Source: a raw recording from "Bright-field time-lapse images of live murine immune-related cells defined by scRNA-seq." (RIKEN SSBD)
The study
The depositors filmed single live mouse cells, then isolated each with an automated cell picker and assigned its type by single-cell RNA sequencing. One set covers three cell lines; the other covers primary peripheral blood mononuclear cells (CD4+ T, CD8+ T and B cells).

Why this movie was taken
It is one of many single-cell recordings in a collection linking label-free images to sequencing-defined cell type, and was not chosen for any event. It shows one primary blood CD8+ T cell; any other cell in view is of unknown type. No treatment, stimulus or control is recorded; medium, temperature and substrate are unknown. Greyscale bright field, 20x objective, one focal plane: brightness is optical contrast and depends on focus, not a reporter. 30 frames, 1 min apart, 0 to 29 min. The field is 32 x 32 µm, enlarged 4x from 100 x 100 px (0.08 µm per pixel as shown; original 0.32 µm), so fine detail is limited. Contrast is fixed; no frames were dropped or averaged. The crop appears re-centred on the cell each frame (inferred), so travel cannot be read from position, and neighbours or debris may shift as the crop moves.

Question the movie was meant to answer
What do the shape, outline and internal texture of this cell look like over 29 min, and do they change?

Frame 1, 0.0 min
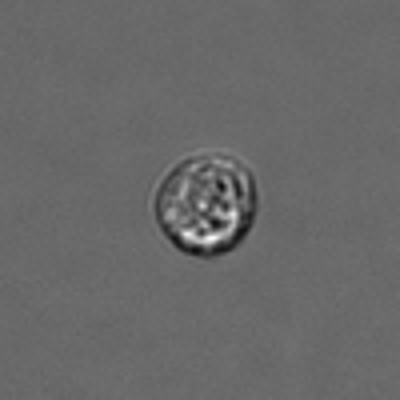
A circulating CD8+ T cell is a small lymphocyte whose nucleus fills most of its volume, leaving a thin shell of cytoplasm for mitochondria, the centrosome, Golgi and any granules. Beneath its membrane, cortical actin, linked to the membrane by ezrin-family proteins and tensed by myosin II, normally keeps a resting cell round. In other work, chemoattractants briefly switch those linkers off at one site, freeing Rac to drive actin there, and the cell polarises into an actin-rich leading edge and a trailing uropod (PMC7073024). No stimulus is recorded here, so the movie asks how far this cell holds or changes its shape and internal organisation on its own over 29 min.

At the start the cell is rounded and unpolarised, about 8 µm across, with a smooth, continuous outline and no visible lamellipodium, uropod or blebs. That fits a quiescent, weakly attached cell under even cortical tension, and gives no sign of membrane breakdown. Its interior is coarsely mottled, probably from condensed chromatin overlapped by organelles, though nothing marks the nuclear boundary. The stronger contrast along one side is probably uneven illumination, since rounded cells in other recordings of this collection show a similar shading with a fixed direction; it does not locate the nucleus. No other cell touches this one, so contact with a neighbour is not shaping it.

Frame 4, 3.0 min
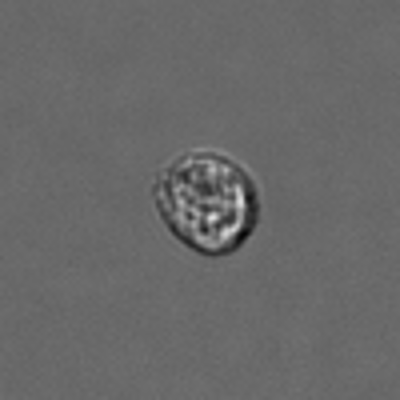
The T cell's cortex is less quiet than the first frame suggested. After a slightly angular outline at 1 min and a round one at 2 min, the cell now bulges on one flank and is slightly oval. The bulge is a shallow, smoother rim about 1 µm deep, set off by a curved line from the mottled body, as if membrane and clear cytoplasm have pushed out ahead of the nucleus and organelles. Either local actin polymerisation is starting a small lamella, or the cortex has briefly yielded and internal pressure has raised a low bleb. Its breadth does not decide between them, and a tilted or rolling cell could also expose such a rim. It appears in one frame only, so it is not yet polarisation.

The internal mottling rearranges every minute, too fast to track single spots. Organelle movement, rolling of a loosely held cell and small focus shifts could all contribute. Overall size is nearly unchanged, so nothing suggests swelling or lysis.

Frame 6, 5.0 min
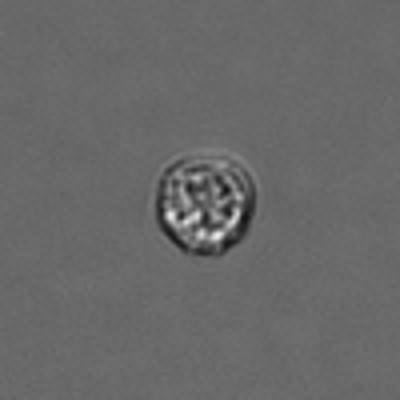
The T cell has taken back its flank bulge. By 4 min that side is again a continuous, rounded contour, so the bulge lasted less than about two minutes and did not become a leading edge. Such quick reversal fits a low bleb, in which actin reassembles under the lifted membrane and myosin II draws it in. A lamella that failed to gain adhesion, or a rolling cell turning the rim out of view, would look similar.

At 5 min a different part of the margin, roughly a quarter turn or more from the first site, pushes out as a low, blunt, squared-off bump well under 1 µm deep. If real, it suggests the cortex is yielding at changing places rather than being held to one axis, as polarisation would require. One frame cannot establish that. Much of the inner mottling at 5 min is the 4 min pattern turned by about 30° in the plane of view. The cell is therefore turning slowly as a unit, and the same structures stay in focus, so a large roll did not bring the bump into profile. Diameter stays near 8 µm, and the cell looks intact and still unpolarised.

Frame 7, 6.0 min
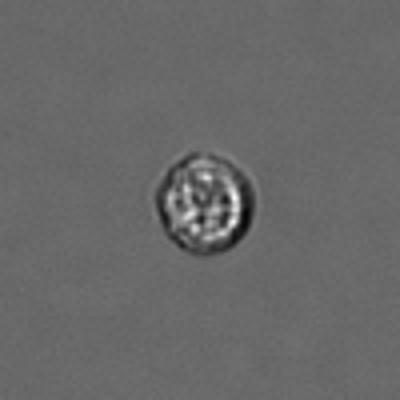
The T cell has lost the squared-off bump within a minute: that part of the margin is now evenly curved. On roughly the opposite side, a broad, gently curved margin has drawn into a low, blunt peak, with a small, smooth, lens-shaped area just inside it. This could be a shallow pocket of organelle-poor cytoplasm beneath briefly yielding cortex, with actin and myosin II restoring the first site. The inner mottling is largely the 5 min pattern turned by about 20° in the plane of view, which leaves little room for a roll that would hide the bump. The bump was therefore probably withdrawn. No deformation has yet lasted long enough to set a front-rear axis, which weakens the case for early polarisation.

The shell between the mottled interior and the outline looks thicker along the flank that has carried the heavier rim from the start. Because this shading keeps its direction while the interior turns, it is probably optical and does not show an off-centre nucleus. The cell remains about 8 µm across with an unbroken outline, so the changes look like reshaping without evident swelling.

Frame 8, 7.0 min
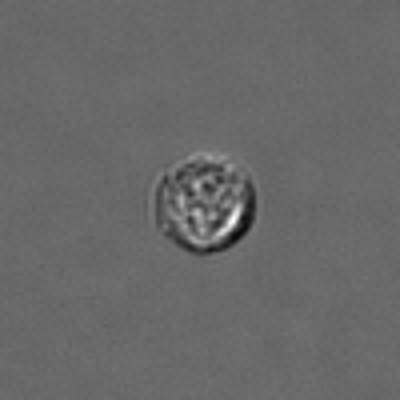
The T cell is still deforming its surface locally without settling on an axis. The lens-shaped clear area under the blunt peak is no longer distinct, and the margin there has become faint and finely uneven. This could be cortex settling or ruffling slightly, but a tilt that carries this edge out of focus would also weaken its contrast.

A neighbouring flank now has a smooth, flattened strip well under 1 µm deep, with a small corner at each end, outside the mottled body. It resembles a smaller version of the 3 min rim: probably organelle-poor cytoplasm beneath a low bleb or small lamella, though rolling could expose it too.

The heavier shell remains on the side it has occupied since the start, whichever flank is deforming, its inner boundary now strongest along a shorter arc. That constancy fits uneven illumination better than an off-centre nucleus, so it carries no reading of nuclear position. Diameter remains about 8 µm, with no sign of swelling or sustained polarisation.

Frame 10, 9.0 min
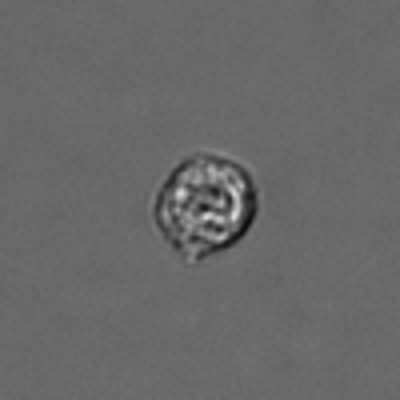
The T cell briefly rounds up, then puts out its most distinct protrusion so far. By 8 min the flattened strip has merged back into an almost circular outline, apart from a small irregularity on another flank. By 9 min the margin about a fifth of a turn from the former strip tapers into a narrow, blunt tip about 1 µm long, making the cell slightly teardrop-shaped.

Unlike the broad, shallow rims, this narrow tip with sloping shoulders suggests a focused push by local actin assembly, or membrane drawn out at a small adhesion as the cell shifts. A tiny bleb or attached particle remains possible. It could be an incipient uropod, but no opposing lamella is visible and it appears in only one frame, so polarisation is not established.

The inner contrast fades at 8 min and returns at 9 min without a change in size, as a small focus change would produce, so neither frame reveals nuclear movement. The main body stays about 8 µm across, without evident swelling.

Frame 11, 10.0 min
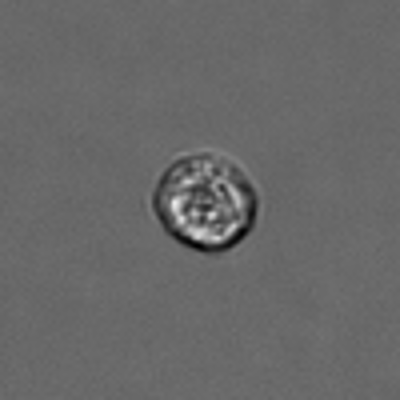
The T cell has lost its narrow tip within a minute and is nearly round again: the margin where the tip stood is now continuous, smooth and slightly flattened. A protrusion this brief is unlikely to have been an incipient uropod, which would normally last and be paired with a leading edge. Local actin may have disassembled, or myosin II may have pulled the membrane back after a weak adhesion let go. Rolling could also have turned the tip out of profile, and a loosely attached particle could have drifted off.

On the opposite flank, a greyer, less granular zone about 1 µm deep now separates the mottled body from a faint outline. It could be organelle-poor cytoplasm under relaxed cortex, but this flank has had the weakest edge contrast from the start, so illumination may exaggerate it. The heaviest contrast is back on its usual side, which gives no evidence that the cell tilted. The body remains about 8 µm across and intact, so its surface activity still looks transient rather than polarised.

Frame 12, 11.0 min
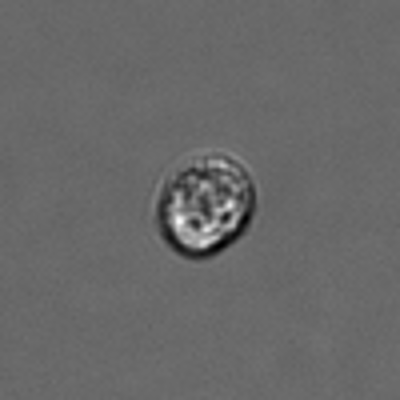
The T cell has gone from nearly round to a short oval, roughly 9 by 7.5 µm, with one flank straightened and a blunt, evenly curved pole at one end of the long axis. Cortical tension may have become uneven, with myosin II pulling harder along the flattened side. The change involves the whole body rather than a local bump, but a slightly flattened cell turning to a new view would also look oval. The smooth pole is not a lamella or a uropod, and one frame does not make an axis.

The clear zone seen at 10 min has filled with mottled texture, while a similar pale, shallow strip now lies outside the mottled body on the neighbouring flank. Either the cortex has yielded at a new place, or the same organelle-poor region has rolled round. Two compact spots now stand out near the blunt pole, possibly vesicles, granules or chromatin clumps brought into focus. The outline stays unbroken, without evident swelling.

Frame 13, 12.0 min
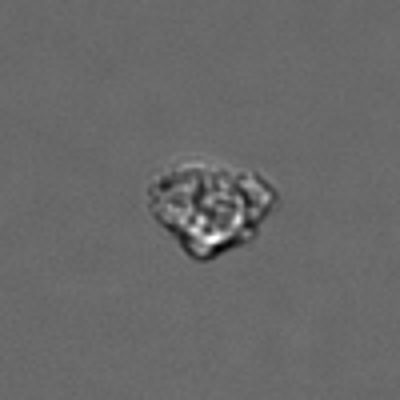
The T cell abruptly loses its rounded form and pushes out several lobes at once, its largest deformation so far. Within a minute it has become angular and about 10 µm long, with a pointed lobe roughly 2.5 µm deep on one side, a blunt bulge about 1 µm deep at the former smooth pole, a small knob between them and a tapered opposite end. Rolling of a nearly round cell cannot explain this, so the cortex itself is being remodelled.

The blunt bulge and knob resemble blebs, where pressure lifts membrane from weakened cortex; the angular lobe better fits actin-driven protrusion, or membrane held at an adhesion. A curved boundary now sets the lobes off from a rounded inner region, possibly the nucleus staying behind as cytoplasm moves outward.

Projected area appears little changed, suggesting redistribution rather than swelling. Several competing lobes do not make one front-rear axis. Early apoptotic blebbing is also possible; whether the lobes retract will help tell.

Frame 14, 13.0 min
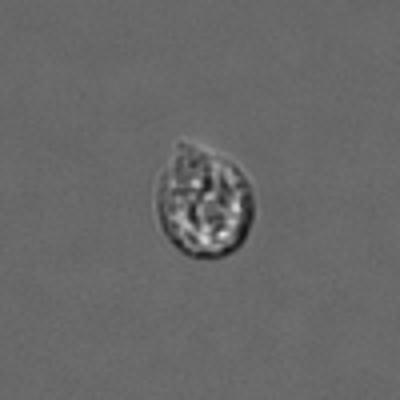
The T cell pulls in its several lobes within a minute and becomes a teardrop, so the 12 min deformation was rapidly reversible. The blunt bulge, knob and angular lobe are gone, and most of the outline is smooth and evenly curved, about 7.5 µm across. Actin has probably reassembled beneath the lifted membrane, with myosin II restoring tension. Apoptotic blebs can also retract, but the regained smooth contour, with no obvious shrinkage or fragments, makes early apoptosis less likely.

One side now tapers to a pointed tip roughly 1.5 µm long, with a nearly straight flank. It resembles the 9 min teardrop but is larger, and probably marks focused actin assembly or membrane held at a small adhesion while the body rounds up. It could be the angular lobe carried round by rotation. The tip region is greyer and less coarsely textured, perhaps thinner cytoplasm. The rounded inner boundary has faded, so the nuclear reading stays tentative, and a single tip in one frame is not yet polarity.

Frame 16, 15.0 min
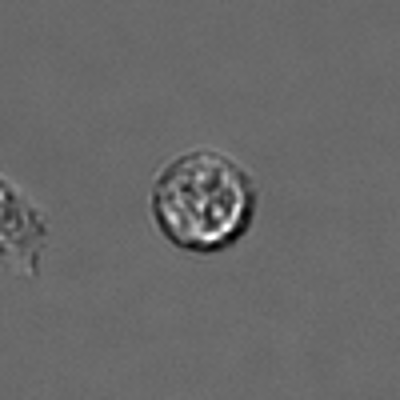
The T cell has rounded up again, showing that its cortex still recovers from the 12 min deformation. By 14 min the 13 min tip is gone, leaving a slightly angular outline with one flattened flank. By 15 min the cell is nearly circular, about 8 µm across, with a continuous margin apart from a slight corner. Myosin II has probably pulled the tip in as its actin disassembled or a weak adhesion let go. Much of the 14 min inner pattern reappears at 15 min turned by about 25-30° in the plane of view, so the last rounding step happened in a cell that turned gently rather than tumbled. The lack of visible shrinkage or fragments further weakens the apoptosis reading.

The heavier rim and bright inner arc at 15 min lie on the same side as the shading in earlier frames and do not turn with the interior. They are probably optical, strengthened by focus, and locate neither the nucleus nor a change in height.

A ragged neighbour of unknown type enters the field: an edge of it shows about 16 µm away at 14 min, and more of it about 8 µm away at 15 min. It was not in view during the 12-13 min deformations. There is no visible contact, and nothing shows that it influences this T cell.

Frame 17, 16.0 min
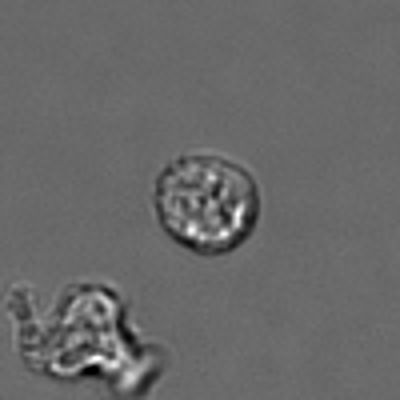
The T cell stays rounded for another minute, still about 8 µm across, so its cortex appears to be holding tension after the earlier lobes and tip. Only minor unevenness remains: a slightly straightened flank beside a shallow, greyer rim well under 1 µm deep, perhaps cytoplasm under slightly yielding cortex. The heavy rim has weakened and its bright inner arc has broken into spots, on the same side as before and without a change in diameter. That fits a focus change within a fixed shading, not a change in cell height.

The neighbour, probably the same cell, now lies almost fully in view, so at least one of the two has moved, though the re-centred crop hides which. It is strongly deformed, with a lumpy body, a thin granular arm and a smooth, blurred knob at the opposite end. This could be a spread, crawling leukocyte or a damaged cell; one frame cannot decide. A gap of about 5.5 µm remains, the closest approach so far, and the T cell sends no protrusion toward it.

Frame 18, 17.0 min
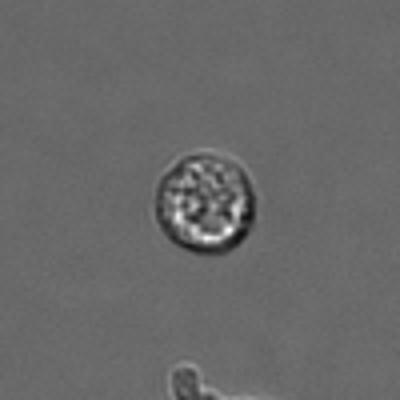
The T cell completes its rounding, becoming almost circular and about 8 µm across. The straightened flank and shallow rim seen at 16 min have merged into an even margin. It has now gone three frames without a lobe or tip, its calmest stretch since the 12 min deformation, which fits a cortex that is again evenly tensed by actin and myosin II. The bright inner arc has rejoined beneath a heavier rim, on its usual side and with no clear change in diameter. Fixed shading with a small focus change explains this better than nuclear movement.

The neighbour, if it is the same cell, now shows only a finger-like process about 2 µm wide, roughly 8.5 µm from the T cell. It is granular and probably the thin arm seen at 16 min, with the body just out of view. If so, the two cells have shifted by about 14 µm relative to each other within a minute. A fast-crawling leukocyte could do that, but drift of the round, weakly held T cell would look the same. They show no contact, and the T cell shows no visible response.

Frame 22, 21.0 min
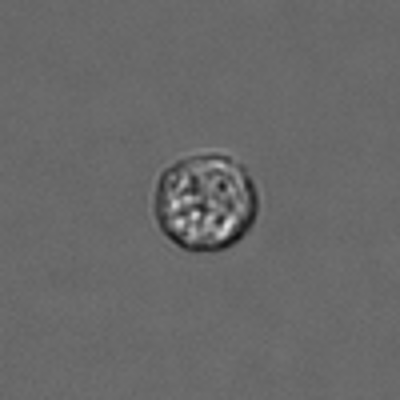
The T cell's calm spell ends with one brief surface deformation, which it reverses within a minute. It stays nearly circular at 18 and 19 min, making five frames without a lobe or tip. At 20 min a broad, rounded cap, about 4-5 µm wide, bulges modestly from one side with a shoulder beside it. The cap is smoother than the mottled body, probably organelle-poor cytoplasm under yielding cortex. By 21 min it is gone and the cell is again about 8 µm across, with only a small step in its margin. A low bleb resealed by actin and drawn in by myosin II fits best, though a failed lamella is possible. The opposite margin turns faint and beaded at 20 min, so tilt or rolling may contribute.

The cortex therefore seems to alternate between rest and short, local yielding, still without a lasting axis. The neighbour is out of view from 18 min, so nearby contact did not trigger the bulge.

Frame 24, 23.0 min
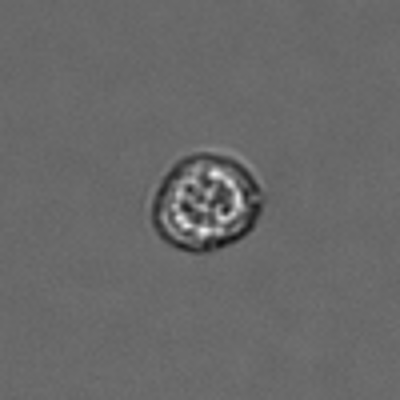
The T cell stays rounded through 22 min, when the step in its margin has smoothed out, then becomes egg-shaped by 23 min, about 9.3 by 8 µm. One flank straightens and meets its neighbour at a blunt corner, as if myosin II tension had become mildly uneven around the cortex. A small adhesion holding the corner, or a slight roll, could look the same. No lobe or lamella extends, so this is weaker than the 12-13 min deformations and still not polarity. The cell's footprint nevertheless grows by almost a tenth within the minute, as if the cell has flattened or spread slightly, though defocus can widen an outline too.

The interior now shows a rounded, mottled core about 5-6 µm across, inside a smoother shell roughly 1 µm thick on most sides. That arrangement fits a nucleus with clumped chromatin surrounded by thin cytoplasm, and it is nearly central. The rim is also heavier all round, so a focus shift may create part of the ring.

A tiny gap breaks the rim at the corner, perhaps a membrane fold, small protrusion or attached particle. With internal contrast preserved, rupture is unlikely.

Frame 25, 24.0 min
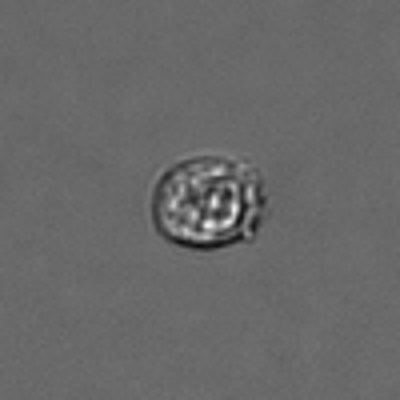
The T cell pushes out a broad, ragged cap on the side where its rim had a corner and tiny gap at 23 min. The cap is about 6 µm wide and 1.5 µm deep, with an uneven, notched edge and small projections at its ends. The gap may therefore have been the first sign of this protrusion rather than an attached particle. The ragged edge fits an actin-driven ruffle or small lamella better than a single pressure-driven bleb, which is usually smooth, though a cluster of small blebs could look similar.

A strong boundary separates the cap from the mottled body, possibly the old cortex left behind or the nuclear edge holding back organelles. The near-central core seen at 23 min is no longer distinct, so that nuclear reading remains tentative. The rest of the outline stays smooth and the cell is about 9 by 7.5 µm, without evident swelling. This looks more like a one-sided front than earlier bulges, but no uropod is visible opposite and it has yet to persist.

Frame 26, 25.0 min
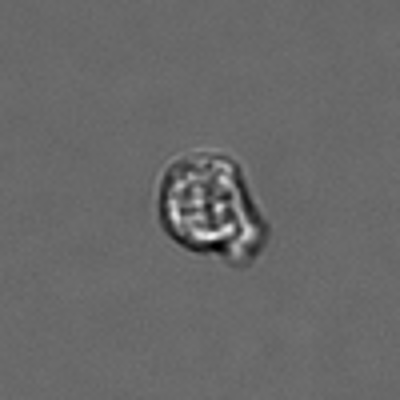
The T cell has gathered its ragged cap into one blunt lobe, so this protrusion is being reshaped rather than simply withdrawn. Most of the cap's broad front has gone, leaving a nearly straight flank that runs into a lobe about 3 µm wide and 2 µm deep, close to one end of the former cap. Actin assembly has probably become confined to that end while myosin II pulls the rest of the margin taut, though a small adhesion holding the lobe as the body rounds up would look similar.

The lobe is smooth, with a faint outer edge, which suggests thin, organelle-poor cytoplasm or an edge out of focus. A notch separates it from the mottled body, where a rounded core again stands out, perhaps the nucleus staying behind. Part of the core's pattern matches that at 24 min after a turn of about 30° in the direction opposite to the lobe's displacement. Turning of the cell in the plane therefore did not carry the lobe to its new place; the protrusion itself moved along the margin.

Protrusion on roughly the same side for two frames makes brief polarity more plausible. The footprint is still about a tenth larger than in the rounded cell, so the cell may be slightly spread. Whether the lobe is a pseudopod, an incipient uropod or a bleb remains open, because the direction of travel is hidden.

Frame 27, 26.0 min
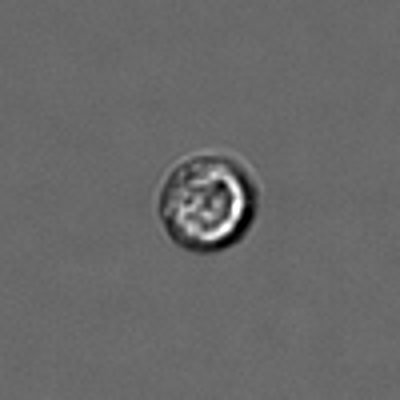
The T cell has withdrawn its blunt lobe within a minute and rounded up to about 7.8 µm across, so the brief one-sided activity of 24-25 min did not become stable polarity. The straight flank and notch are gone too, leaving a continuous margin with only a slight shoulder near the former lobe. The footprint, enlarged by almost a tenth on average since 23 min, returns to its usual value. That fits a cell that had spread slightly and has now let go, rather than one that had swollen. Actin in the lobe has probably disassembled while myosin II re-tensed the cortex, perhaps after a weak adhesion let go. Rolling could hide a lobe, but would not readily explain the return of the whole outline to a circle.

A heavy rim with a bright inner arc is unusually strong here, but it lies on the side that has been shaded in nearly every frame and is not specific to the former lobe. Its strength probably reflects focus, although a taller, rounder cell bending more light cannot be excluded. No fragments or obvious shrinkage appear, so the recovery again argues against progressive apoptotic blebbing.

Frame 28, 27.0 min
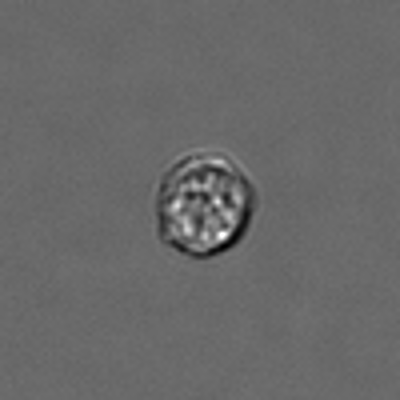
The T cell's renewed roundness lasts only about a minute before its cortex yields again, this time roughly a third of a turn from the lobe withdrawn by 26 min. A smooth crescent about 5 µm wide and no more than 1 µm deep now lies outside the mottled body, making the cell slightly oval, about 8.4 by 7.6 µm. It is probably organelle-poor cytoplasm under a low bleb or early lamella, much like the rim at 3 min, though rolling could bring such a region into profile. A small corner on the far flank may be a second weak spot or a point of adhesion. The move to a new site further weakens the case for a lasting axis.

The bright inner arc breaks into spots as the circular outline is lost, but it also broke up at 16 min while the cell stayed round. A focus change acting on a fixed shading is the likelier cause. The outline is unbroken, with no evident swelling.

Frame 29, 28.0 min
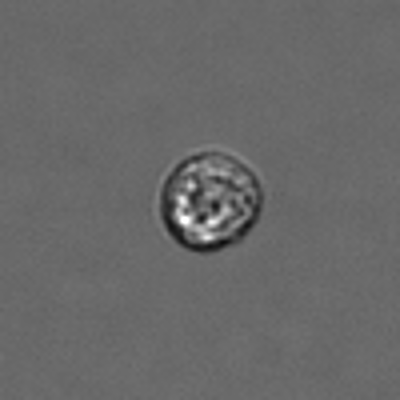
The T cell has taken back its crescent within a minute and is nearly circular again, about 8.1 µm across, so the 27 min bulge was another brief yielding of the cortex rather than the start of a front. The small corner on the far flank has gone too. Granular texture now reaches close to the margin where the clear crescent stood, which fits a low bleb or early lamella being drawn in by actin and myosin II until the cortex again lies against the organelle-rich body. The inner pattern does not match that at 27 min, so rolling may also have turned the clear region out of profile.

Although the cell is round, the bright inner arc stays broken into spots, so a round outline does not by itself produce the arc; focus and fixed shading are the better explanation. One flank keeps a slight flattening with a faint, shallow edge, too small to call a protrusion. The outline is unbroken, without evident swelling or shrinkage.

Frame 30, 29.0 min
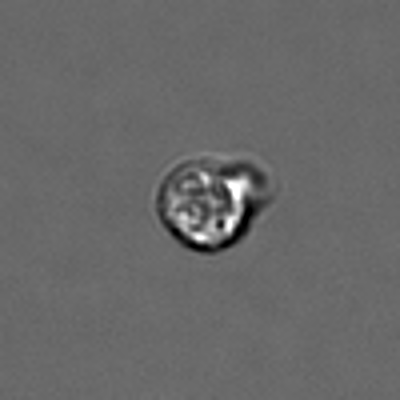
The T cell ends the recording by pushing out a broad, hooked lobe, its largest deformation since the cap and lobe at 24-25 min. Within a minute of near-circularity, one side extends about 2 µm over a base 3-4 µm wide, while the body stays rounded at about 7.5 µm. Rolling alone would not readily produce this, so the cortex has probably yielded locally. The smooth, texture-poor interior suggests organelle-poor cytoplasm entering ahead of the nucleus. A smooth shoulder suits a bleb, but the pointed far corner and faint outer edge better fit a thin, actin-driven pseudopod, or membrane held at an adhesion.

The bright inner arc returns on its usual side although the outline is not circular, so it does not report roundness. No fragments or evident swelling appear. Over 29 min the cell alternates between rounding and brief protrusions, without lasting polarity; whether this last lobe retracts is not recorded.

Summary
A CD8+ T cell's shape reflects a balance between internal pressure, membrane-linked cortical actin, myosin II tension and any local actin assembly or adhesion. Over 29 min this cell repeatedly departed from an approximately 8 µm rounded form and usually recovered within a minute or two. Shallow bulges or rims came and went at 3, 5, 6 and 7 min, and a narrow tip appeared at 9 min. At 12 min several lobes pushed out at once, collapsing to a single tip by 13 min and a rounded cell by 15 min. A calm spell followed to 19 min, then a brief cap at 20 min. From 23 to 25 min the footprint was almost a tenth larger, as if the cell had spread slightly, while a ragged cap at 24 min became one lobe at 25 min; lobe and extra footprint were gone by 26 min. A crescent at 27 min was gone by 28 min, and a hooked lobe ended the recording at 29 min. A neighbour passed at 14-17 min, no closer than about 5 µm, without visible effect. The cortex probably yielded locally and was then re-tensed by actin and myosin II, though neither was labelled. Rolling or focus may explain some smaller changes.

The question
The movie answers the shape and outline parts clearly, but internal texture only partly. The cell was mostly round (0, 15, 17 and 26 min are good examples), with a continuous outline that deformed briefly and reversibly. The 9, 12, 13, 24, 25 and 29 min frames show the clearest departures, with no lasting front-rear axis and no evident swelling or fragmentation. The final lobe's fate is unknown. For comparison, another CD8+ T cell from the same plate repeatedly drew out to about twice its width, often with a narrow tail, whereas one B cell stayed round almost throughout, so this cell is intermediate. The interior stayed coarsely mottled. In some minutes (4-6, 14-15, 17-18 and 24-25 min) part of its pattern persisted, turned by about 10-30°; in most others no match could be made. The heavy rim and bright arc kept nearly the same side while the interior turned, so they are probably illumination and do not locate the nucleus. Focus, rolling and 1 min sampling still prevent following organelles, and the re-centred crop hides travel.

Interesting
1. The T cell's large deformations (12-13, 24-25 and 29 min) were separated by milder activity, including a calm from 15 to 19 min. Cortical weakening may come in bursts. In other cells calcium rises in expanding blebs (PMC7817837) and Rho activity is pulsatile and excitable during retractions (PMC11378911). Confidence is low with three episodes. Calcium imaging with membrane and actin reporters, over hours and many cells, would test this.

2. Its protrusions differed in form: smooth rims, a ragged cap at 24 min and a hooked lobe at 29 min. Blebs and actin-driven protrusions may coexist; in primary CD8+ T cells, lowering Arp3 replaces lamellipodia with transient blebs (PMC7028084). I am moderately sure the forms differ, but unsure of the mechanism. Fast LifeAct and membrane imaging, with Arp2/3 or myosin II inhibition, could separate them.

3. The pointed lobe at 12 min, the 24 min cap and the 29 min lobe emerged on broadly the same side of the view, though the 9 and 13 min tips, the 20 min cap and the 27 min crescent did not. Because the cell turns, this need not be one site on its surface; something outside, such as a patch of adhesive substrate, might favour that side, but chance is plausible. Confidence is low. Tracking the nucleus and centrosome, and comparing adhesive with non-adhesive substrates, would test it.

